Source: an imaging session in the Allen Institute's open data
# One piece of visual cortex, a different set of cells for each kind of scene

Photographs of natural scenes and a natural film seem like much the same thing to show a mouse. The roughly 1,560 excitatory neurons recorded here treated them as unrelated. A cell's average activity during the film predicted its activity when the same film returned nearly half an hour later, with a correlation of 0.84. It predicted nothing about its activity during a stream of photographs: the correlation was −0.01. Spots, small gratings, large gratings and even a blank screen each had their own leading cells.

Running had no fixed effect on these cells either. It halved their activity on a blank screen and raised it by two thirds during the film. Beneath these changes the circuit was steady. Half an hour did not measurably alter its pattern of response to the film, whereas a sideways shift of the eye did.

## The tissue and the hour

Primary visual cortex receives the retina's signals through the thalamus, mainly in layer 4, which passes them up to layers 2 and 3. Each excitatory cell responds to a small region of the scene, its receptive field. Inhibitory neurons, unseen here, adjust that response according to the surrounding scene and the animal's state.

This session, from the Allen Institute's V1 Deep Dive project, covers six planes between 242 and 322 µm below the surface. By depth alone, that is about where layer 3 meets layer 4. The mouse was a five-month-old male whose excitatory neurons made GCaMP6s, a protein that brightens when a cell fires. Each plane was imaged six times a second. Many cells appeared in more than one plane and are counted once.

The mouse had no task. It saw drifting gratings that filled the screen or were confined to a patch, scattered light and dark spots, and five minutes of plain grey. It also saw 118 pictures at about three a second, a loop of 12 of them repeated 40 times, and a two-minute film shown about eight times. Gratings, spots and film each came in two well-separated blocks. The mouse ran for 26% of the time, typically at 34 cm/s, with its pupil 44% wider than at rest.

An "event" below is a rise in a cell's fluorescence (ΔF/F) of at least 25%. Most are probably bursts of spikes. Unless credited to other work, every number comes from this one hour in this one mouse.

## Each kind of scene recruits its own cells

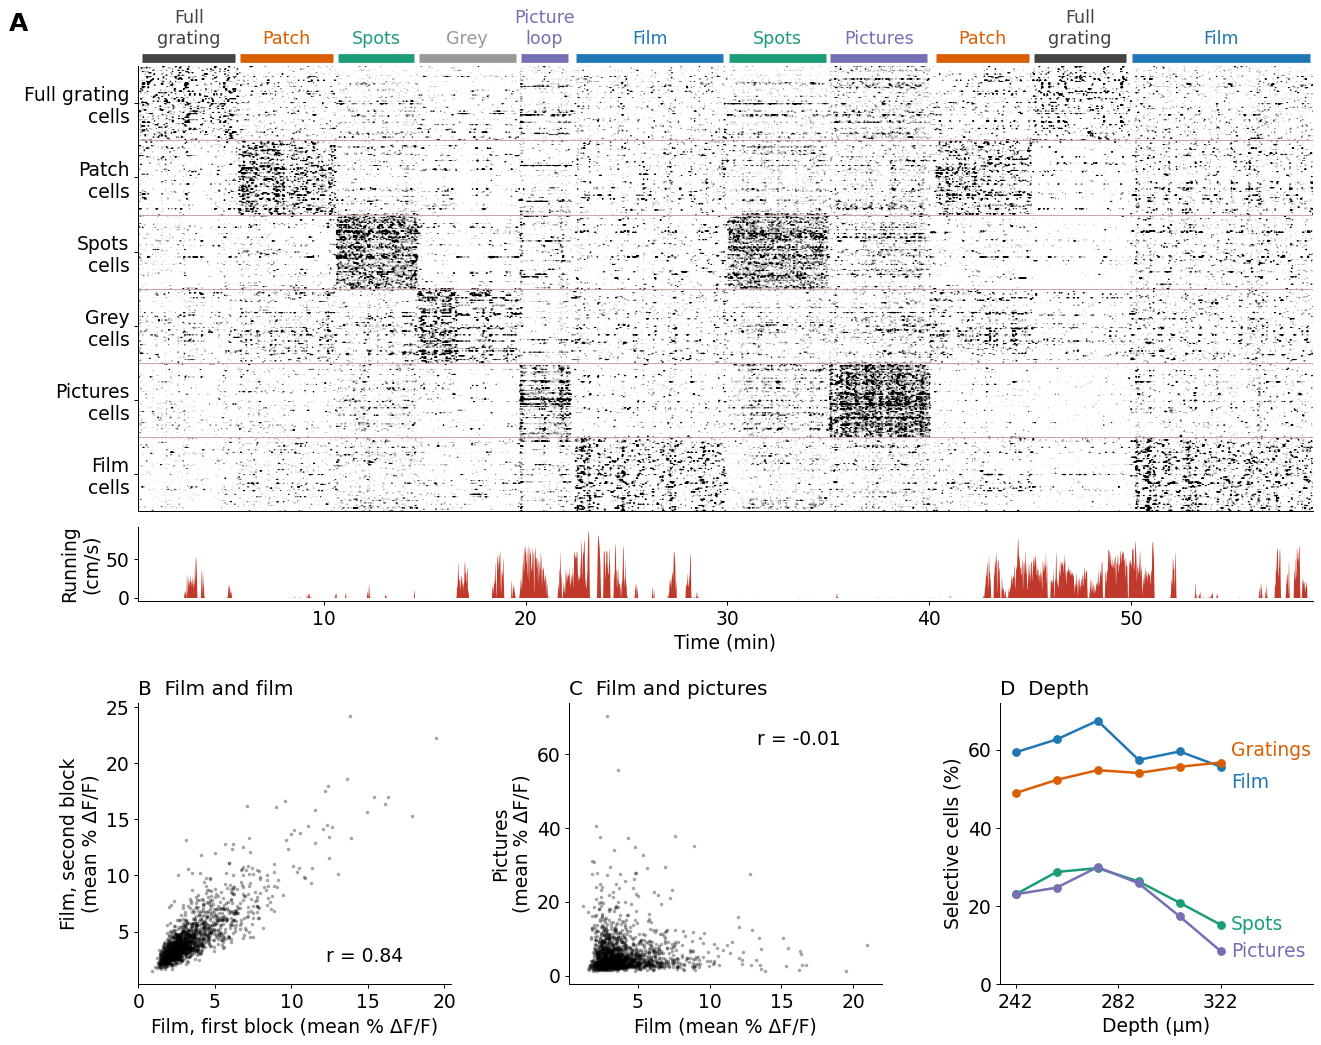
*A: sixty leading cells for each stimulus, one per row; dark means active. Cells were chosen on the stimulus's first block, or the first half of the grey and picture blocks, so later appearances are independent tests. B, C: each dot is a cell. D: the share of cells with a reliable preference at each depth.*

When the stimulus changed, one group of cells subsided and another took over. When it returned, 20 to 45 minutes later, so did its group. Across cells, mean activity in two blocks of the same kind correlated at 0.70 to 0.84. Between different kinds the median correlation was 0.11.

The groups overlapped rather than excluding one another. Of the 156 cells most active for pictures and the 156 most active for the film, 17 were shared, where chance gives 16. The leading picture cells produced 4.9 events a minute during later pictures. During the film they produced 0.86, almost exactly the population average. Picture cells and film cells were intermingled, and close neighbours were hardly more alike in this respect than distant cells.

The mouse sat still through the pictures, with a narrow pupil, but that does not explain the split. With the film restricted to similar periods, the correlation was 0.02. Nor did a cell's position or the glow of the surrounding tissue account for it.

Content explains part of it. The first and second minutes of the film recruited fairly different cells, correlating at only 0.32. Yet two entirely different sets of 59 pictures, compared across the halves of their block, recruited much the same cells (0.70), and the picture loop drew on them too (0.51). Something common to the pictures therefore selects these cells.

My guess is timing. Pictures replace the whole scene abruptly, which should favour cells with brief, quickly recovering inputs. A film offers continuous motion. Differences in contrast or fine detail could do the same, and the images were not available to check.

## Few cells are active at once, but most respond to something

At any moment 2.7% of cells were above the event threshold. The median cell produced 40 events in the hour. The median event was a 42% rise, one in a hundred exceeded 190%, and large events fell to half their height in about 1.2 seconds. Even its best grating drew an event from a typical tuned cell on only 29% of full-screen trials and 38% of patch trials.

Within any one stimulus, a minority did much of the work. The busiest tenth of cells supplied 27% of events during the film, 46% during full-screen gratings and 55% on grey (22%, 38% and 46% once lucky streaks are discounted). Because the minority kept changing, the busiest tenth over the whole hour supplied only 23%.

Likewise, 54% of cells reliably distinguished among gratings, 61% among moments of the film, 22% among pictures and 24% among spot positions, although the four tests were not equally sensitive. Chance would give about 1% per test. Fully 88% did at least one of these things, and under 3% did all four. A cell that looks unresponsive under one stimulus usually responds to another. A plausible cause is inhibition that keeps cells below their firing threshold until a well-matched input arrives. Cells that never fired would have been missed, but so would most single spikes.

## Running lowers the background and raises the response

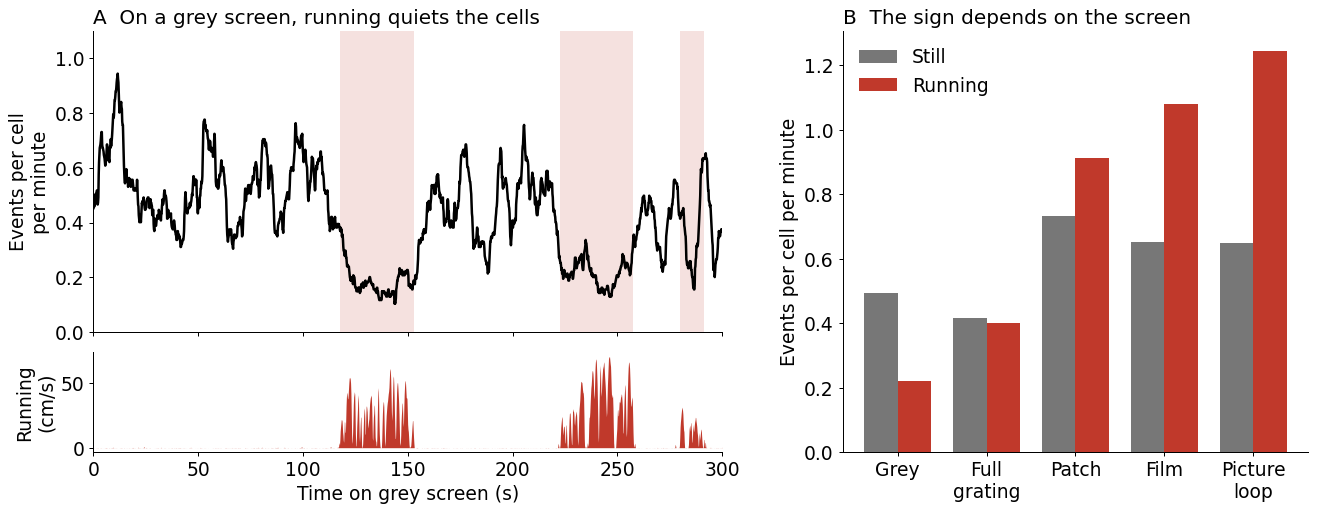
*A: population activity during five minutes of grey screen, with running shaded. B: activity at rest and while running, for five kinds of screen. The picture loop's resting value covers only 24 seconds.*

On the grey screen, running cut activity from 0.49 to 0.22 events per cell per minute. Activity fell in all three bouts and recovered after each. Seventy-five cells dimmed substantially both in the first bout and in the later ones, while only 16 brightened in both. That handful behaved like dedicated running cells against a quieter background.

During the film the effect reversed. For the same seconds of film within the same block, running raised activity from 0.65 to 1.08, a factor of 1.65 (95% interval 1.3 to 2.0). The film thus drove 1.3 times the grey-screen activity in the resting mouse, and about five times in the running mouse. Counting smaller signals too softens both effects, to a 30% fall and a rise of about 40%.

Responses also became more repeatable. The pattern across cells for one second of film correlated at 0.28 between two running viewings and 0.17 between two resting ones. About a third of that gap arose because the running mouse looked in a more consistent direction.

Gratings showed how selective the boost was. Tuned cells responded to their best grating 35% more strongly during running when it filled the screen, and 53% more strongly when it was a patch. Their activity during gratings at right angles to it barely changed. Total activity under full-screen gratings did not rise, but rest and running there fell largely in different blocks; within the first, it was about 1.4 times higher during under a minute of running.

Movement of the brain under the microscope is an unlikely cause, since it would not change sign with the stimulus. The film's boost remained away from rapid eye movements. A moderately wide pupil without running gave no boost: 0.61 events a minute, against 0.73 with a narrow pupil.

Stronger visual responses during running are well known. The fall on grey is less expected. Other studies found that running raised spontaneous or grey-screen activity (Ayaz and colleagues, Current Biology, 2013; Pakan and colleagues, eLife, 2016), or had weak and mixed effects on it (Dipoppa and colleagues, Neuron, 2018). Pakan and colleagues also found that running activates all three major classes of inhibitory neuron when the screen is lit. If excitation and inhibition rise together, weakly driven cells could lose while strongly driven cells gain. That would fit this session, but the fall rests on only 69 seconds of running.

## Deep and upper cells follow the animal's state differently

Across just 80 µm, the cells changed character (panel D of the first figure). Among 1,048 cells at 242 to 290 µm, 26% distinguished among the pictures and 27% had a receptive field that spots could reveal. Among 282 cells at 322 µm, the shares were 8.5% and 15%. The deep cells were not simply harder to see. The gap held between cells with equal measurement noise, and deep cells did about as well as upper ones with gratings (57% against 53%) and film (56% against 63%).

It is tempting to conclude that deep cells dislike flashed images, but the picture loop complicates that. There, with 40 showings of each picture rather than eight, 16% of deep cells and 19% of upper cells were selective. The mouse ran through most of the loop, whereas it sat still for nearly all the spots and the 118 pictures. During those pictures deep cells were half as active as upper cells. While the mouse ran in the loop they were 93% as active.

The film shows that state acts at both depths. Running multiplied the event rate by 2.1 in the deepest plane and by 1.5 in the upper four, a difference that shrinks when smaller signals are counted. At rest it was the upper cells that varied. They were about a quarter more active with a narrow pupil than with a wider one, while the deep cells barely changed. The stimulus probably matters too: with the pupil narrow, deep cells were three quarters as active as upper cells during the film, but half as active during pictures.

One guess is that drowsiness favours firing in layer 3, while running favours cells nearer layer 4, perhaps because the thalamus then relays more. The layers were not confirmed anatomically.

## A large grating nearly cancels the response to a small one

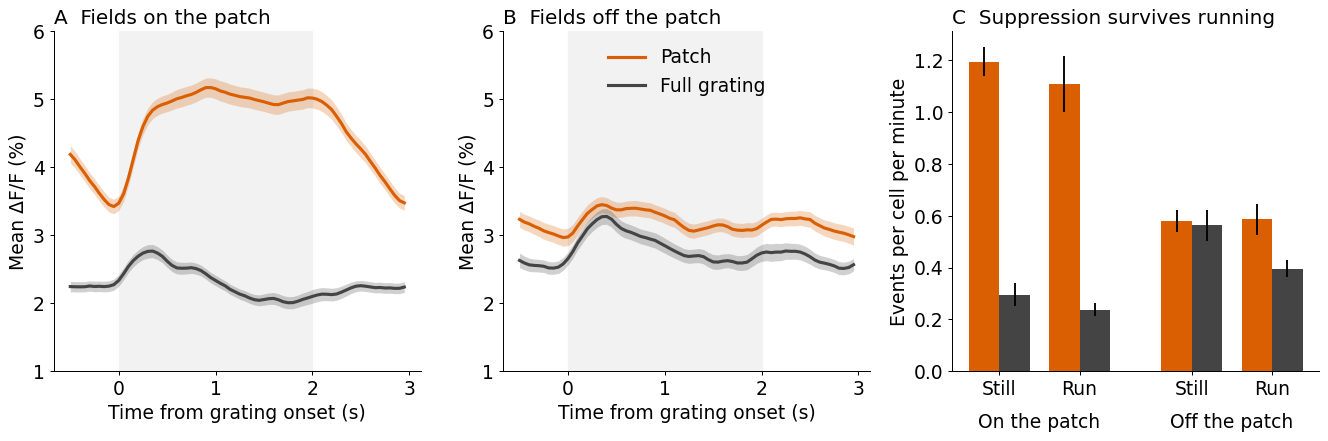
*A, B: mean responses of cells whose receptive fields lay on or off the patch; shading marks the two-second grating. The patch trace starts higher because the previous response is still fading. C: event rates at rest and while running. Bands and bars show standard errors across trials.*

The 161 cells whose receptive fields lay within about 10° of the patch's centre produced 1.20 events a minute to the patch in the resting mouse. When the grating filled the screen they produced 0.30, no more than on plain grey (0.29). Their average response to the large grating peaked after about a third of a second and was gone by about one second. Their response to the patch lasted throughout. For 120 cells with fields well off centre, the two sizes were equivalent at rest (0.58 and 0.56), although the full screen gave about a third less during running.

This is surround suppression, in which stimulation outside a receptive field weakens the response to what lies inside. Other work attributes it partly to somatostatin-containing inhibitory neurons that pool activity over a wide area. Cells that answer small spots may be especially prone to it, since across all cells the full screen gave about half the patch's activity. Suppression also reached the cells that were busiest on grey. Their rate fell from 1.9 events a minute to 0.8 during the block of full-screen gratings.

The large grating did not weaken every cell. About as many cells were tuned to it as to the patch (38% and 36%), including about 30% of the centred cells. Among tuned cells, 36% responded at least twice as strongly to the patch and about a quarter at least twice as strongly to the full screen, some doubtless because the patch missed their fields.

Ayaz and colleagues found that running weakens surround suppression. Here it did not, although running came mostly in the later blocks. In the centred cells, the full screen yielded 25% of the patch's activity at rest and 21% during running. Their study counted spikes and used gratings up to 60° wide, so a whole screen may recruit suppression that running cannot lift. Calcium events could also miss a recovery made of single spikes.

## Responses shift with the eye and hold over time

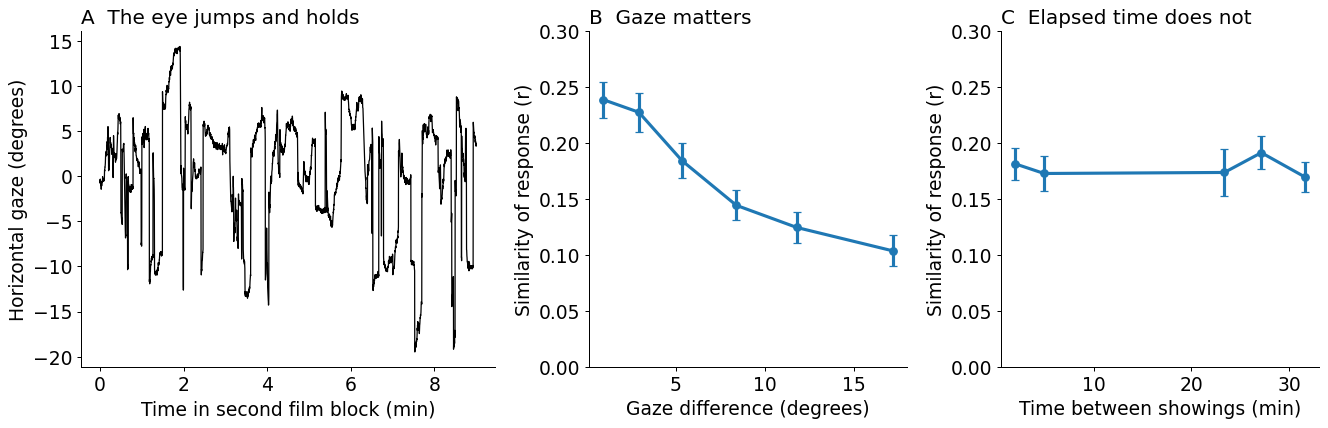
*A: horizontal eye position during the film, in approximate degrees judged from how far receptive fields moved. B, C: similarity of the population's response to the same second of film on two viewings, against the difference in gaze and the time between them.*

Though its head was fixed, the mouse's gaze ranged over roughly 20°. The eye made a large jump about 1.5 times a minute at rest and 8 times a minute during running. That range matters, because the map of visual space shifted by only about 25° from one edge of the imaged tissue to the other.

Receptive fields moved with the eye. In screen coordinates, 240 cells had a detectable field. Relative to the eye, 375 did, while eye positions taken from the wrong times gave only 199. Both blocks of spots independently indicated the same amount of shift. Of the 375 cells, 161 responded detectably only to light spots, 183 only to dark spots and 31 to both.

Two viewings of the same second of film gave patterns correlated at 0.24 when gaze matched within 2°, and at 0.10 when it differed by more than 14°. The decline was nearly the same with the mouse at rest on both occasions. Elapsed time had no such effect: the correlation was 0.18 for viewings two minutes apart and 0.18 for viewings half an hour apart.

Direction preferences held too. Of 203 cells tuned in both full-screen blocks, 44 minutes apart, 82% kept their preferred direction within 30°, against 25% by chance. Most of the others favoured the opposite direction. Among all cells tuned in the first block, whatever they did later, 71% stayed within 30°. Overall strength was less stable. Resting activity during the film rose from 0.54 to 0.78 events a minute between blocks, and a slow brightening of the image may have contributed.

Film responses are known to drift over weeks (Marks and Goard, Nature Communications, 2021), and changes in behaviour can contribute to apparent drift (Sadeh and Clopath, eLife, 2022). Here a plain mechanism accounts for some of the variation within an hour. The cells are wired to the retina, and a moved eye gives them a different part of the film.

## A broad first response fades within seconds

The busiest eight seconds of the session came when the picture loop began, after five minutes of grey. During its first two passes, cells averaged 3.0 events a minute. By passes five to ten, about 15 to 40 seconds in, the rate was 0.8, although the mouse was now running fast. That was a trough, and the remaining passes averaged about a third more.

The lead partly changed hands. The tenth of cells that would lead the later passes kept 70% of their opening event rate, whereas the opening's own leaders kept about a third. Synapses that weaken with use, or inhibition that builds up, could produce the fall. The 118 pictures, which recurred far less often and were seen at rest, showed no such decline.

This happened only once, however, and the mouse started running at the same moment. A later pass, soon after running resumed, reached 2.6 events a minute with pictures that were by then familiar. Arousal may therefore matter as much as novelty.

## What the session suggests

These neurons appear to hold narrow preferences that last the hour, while circumstances decide which of them fire. The kind of scene selects the group, the surround removes many members, running widens the gap between driven and undriven cells, and the eye sets what each one sees. Whether the quieting on grey and the change with depth are general features of this tissue will take other mice to settle.

